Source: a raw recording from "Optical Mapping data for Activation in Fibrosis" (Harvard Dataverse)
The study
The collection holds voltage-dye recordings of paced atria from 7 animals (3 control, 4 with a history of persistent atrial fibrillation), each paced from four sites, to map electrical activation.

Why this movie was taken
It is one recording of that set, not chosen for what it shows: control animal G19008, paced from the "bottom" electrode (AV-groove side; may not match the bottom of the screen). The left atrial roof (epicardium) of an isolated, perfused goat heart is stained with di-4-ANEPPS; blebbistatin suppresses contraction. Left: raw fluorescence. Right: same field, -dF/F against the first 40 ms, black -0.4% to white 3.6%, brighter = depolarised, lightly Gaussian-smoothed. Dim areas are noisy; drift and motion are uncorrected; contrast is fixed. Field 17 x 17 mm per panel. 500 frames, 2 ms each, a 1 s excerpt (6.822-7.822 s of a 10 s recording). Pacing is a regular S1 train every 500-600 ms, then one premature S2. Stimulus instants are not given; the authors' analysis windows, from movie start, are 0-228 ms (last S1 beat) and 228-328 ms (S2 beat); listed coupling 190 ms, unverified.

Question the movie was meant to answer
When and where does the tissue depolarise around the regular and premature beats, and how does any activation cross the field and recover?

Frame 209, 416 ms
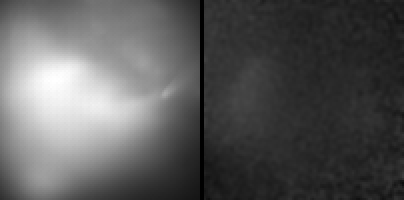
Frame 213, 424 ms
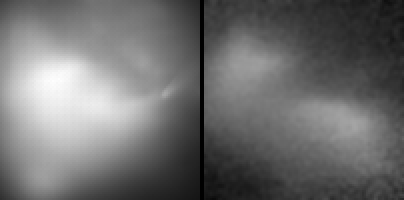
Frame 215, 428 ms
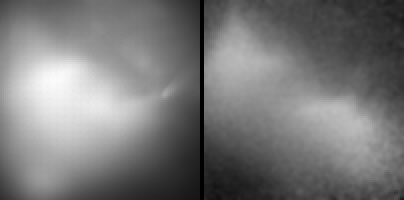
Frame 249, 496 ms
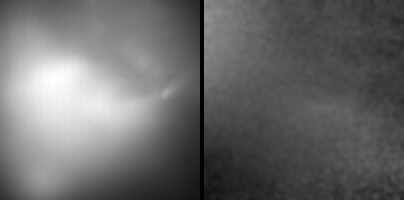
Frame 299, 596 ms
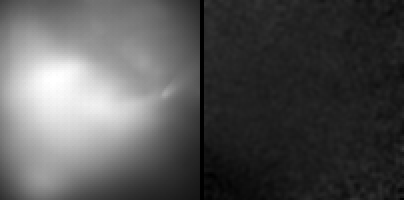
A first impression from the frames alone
Two unscheduled, self-ending beats follow the premature beat in a control atrium. Seen: after the premature wave had crossed and mostly recovered, the tissue fired again at about 414 ms and 606 ms, each time in a new activation order, then stayed silent to 998 ms. The background describes only the S1 train and one S2. Known: slowed premature conduction and short action potentials favour re-entry, and they can do so without fibrosis. Inference: at roughly 0.6 m/s, a 150 ms return time implies a path of about 9 cm, far larger than the 17 mm field. If this is re-entry, a large loop (around vein orifices or the mitral ring, for example) or one with slow segments outside view is likelier than a small rotor here. Ectopy and unlisted stimuli remain possible.

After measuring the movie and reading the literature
Extra beats follow a premature beat
After an early paced beat, the roof of one healthy goat's left atrium fired twice more by new routes and then stayed quiet for the rest of the one-second clip; extra beats appeared in 3 of 6 recordings examined, and this small view cannot show what caused them.

What is untested comes first: no stimulus log, full recording, endocardial map or ventricular record exists here, so the cause of the extra beats cannot be established. No circuit was seen in any of five fully recorded extra beats.

The observation itself is sound. The left atrial roof of one control goat depolarised four times: S1 near 100 ms, S2 near 270 ms, then near 422 and 614 ms, followed by about 380 ms of silence to the end. All four are in raw fluorescence at similar size, so display scaling or smoothing did not create them. S2 repeats the S1 order (r=0.97). Beat 3 differs only partly (0.64 with S1, 0.72 with S2); beat 4 differs clearly (-0.10 with S1). Beat 3 starts left of centre with a second lower-right spot; beat 4 enters at the left edge.

Re-entry is plausible. Tissue recovers 80% in 106-124 ms, so it could fire again 147 ms after S2, and apparent speed rises to 1.07 and 1.25 m/s, as if fronts arrive obliquely or from depth (inference). Against it, intervals are unequal, entry sites change, and S2 slows only mildly. Ectopy elsewhere, AV-nodal echo, intrinsic origin for beat 4 and unlisted stimuli remain open.

Timing needs caution. Tissue S1-S2 is 168 ms near the earliest site, against a listed 190 ms. G19009, G19003 and G19011 lie within about 8 ms of their listed values; G19004 is later than listed, about 272 against 240 ms. Only this recording is clearly early, which a stimulus cannot produce, so listing and file disagree.

Extra beats occur in 3 of 6 recordings: 2 of 3 controls and 1 of 3 AF-history animals, where they continue to the clip's end. G19011's jumps are a ring and a step artefact, and G19004 shows one slow, partial S2. Seven animals, one site each, support no group claim.

Beat 3's second spot leads tissue between by 1.1-1.6 ms at 25% threshold and survives in the raw panel, but by less than one frame, shrinking to 0.5-0.7 ms on its nearer side at 50%. It lies at the paced earliest site, yet no other extra beat repeats this, so a shared transmural connection is now given low probability.

The matching paper says S2 sometimes started AF and excluded one early beat; it analyses only S1 and S2. Runs of atrial beats after a short-coupled S2 in healthy sheep, attributed to re-entry, are published (PMC8654241). What remains new is the optical activation order of one known kind of response in one goat.

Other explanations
1. Ectopic or triggered beats elsewhere, for example a vein sleeve, about 25%. For: short run, changing entry. Against: no focus seen. Not separable from re-entry here.
2. AV-nodal echo or retrograde conduction, about 10%. For: whole heart was perfused. Against: different intervals and entry; no ventricular record. Untested.
3. Intrinsic sinus origin, about 8%. Beat 4 falls 510 ms after S1, within the 500-600 ms S1 range. Against: beat 3 at 147 ms is too early, S2 or beat 3 should reset the sinus, and nothing fires for over 380 ms afterwards.
4. Unlisted stimuli, about 11%. For: no stimulus times; S1-S2 of 168 ms conflicts with the listed 190 ms; beat 3's second spot lies at the S1/S2 earliest site. Against: protocol has one S2; the left spot leads; beat 4 enters at the left edge with no interior early spot.
5. Artefact, about 1%: raw signal, full action potentials and ordered spread argue against it.

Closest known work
Nearest: PMC8654241, opened: healthy sheep in vivo, 8 S1 at 500 ms and one S2 in 10 ms steps; runs of premature atrial beats after S2 in 10 of 14 (proximal vein pacing, 1-147 beats) and 2 of 14 (distal, 1-6), more near the refractory limit, read as re-entry. Same: healthy large-animal atrium, near-identical protocol, short runs. Left as new: only the optical epicardial activation order of two such beats in one control goat's left atrial roof.
PMC8496790, opened: same animals by inference; says S2 could start AF, does not describe these beats.
PMC13743581, opened: burst-induced AF averaging 8.98 s in wild-type goats; bursts, not one S2.
PMC7074567 and PMC9390318, abstracts only: extrasystoles and endo-epicardial asynchrony in patients' right atrium.
PMC1502043, search opening only: sinus-node echo beats.

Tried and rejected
Duplicate frames: none. Projection: none, single-plane epifluorescence, but depth is mixed, so an intramural front can look like a surface spot. Averaging and smoothing: cannot create beats, which are in the raw panel; they can blur sub-frame leads, though the second spot survives in the raw panel. Excerpting: the clip was cut around S1 and S2, so 'self-ending' means only about 380 ms of silence, and earlier spontaneous beats cannot be excluded.
Second spot as noise: rejected (after a failed array-size run). G19011 jumps as beats: rejected. G19004 two-step rise as an extra beat: rejected, at most two depolarisations per block. Specific to controls: rejected (G19003). Universal after S2: rejected, 3 of 6 lack them. Paced site re-used by extra beats generally: rejected. Literature searches found no goat roof optical map of post-S2 beats; limited to openly licensed papers.

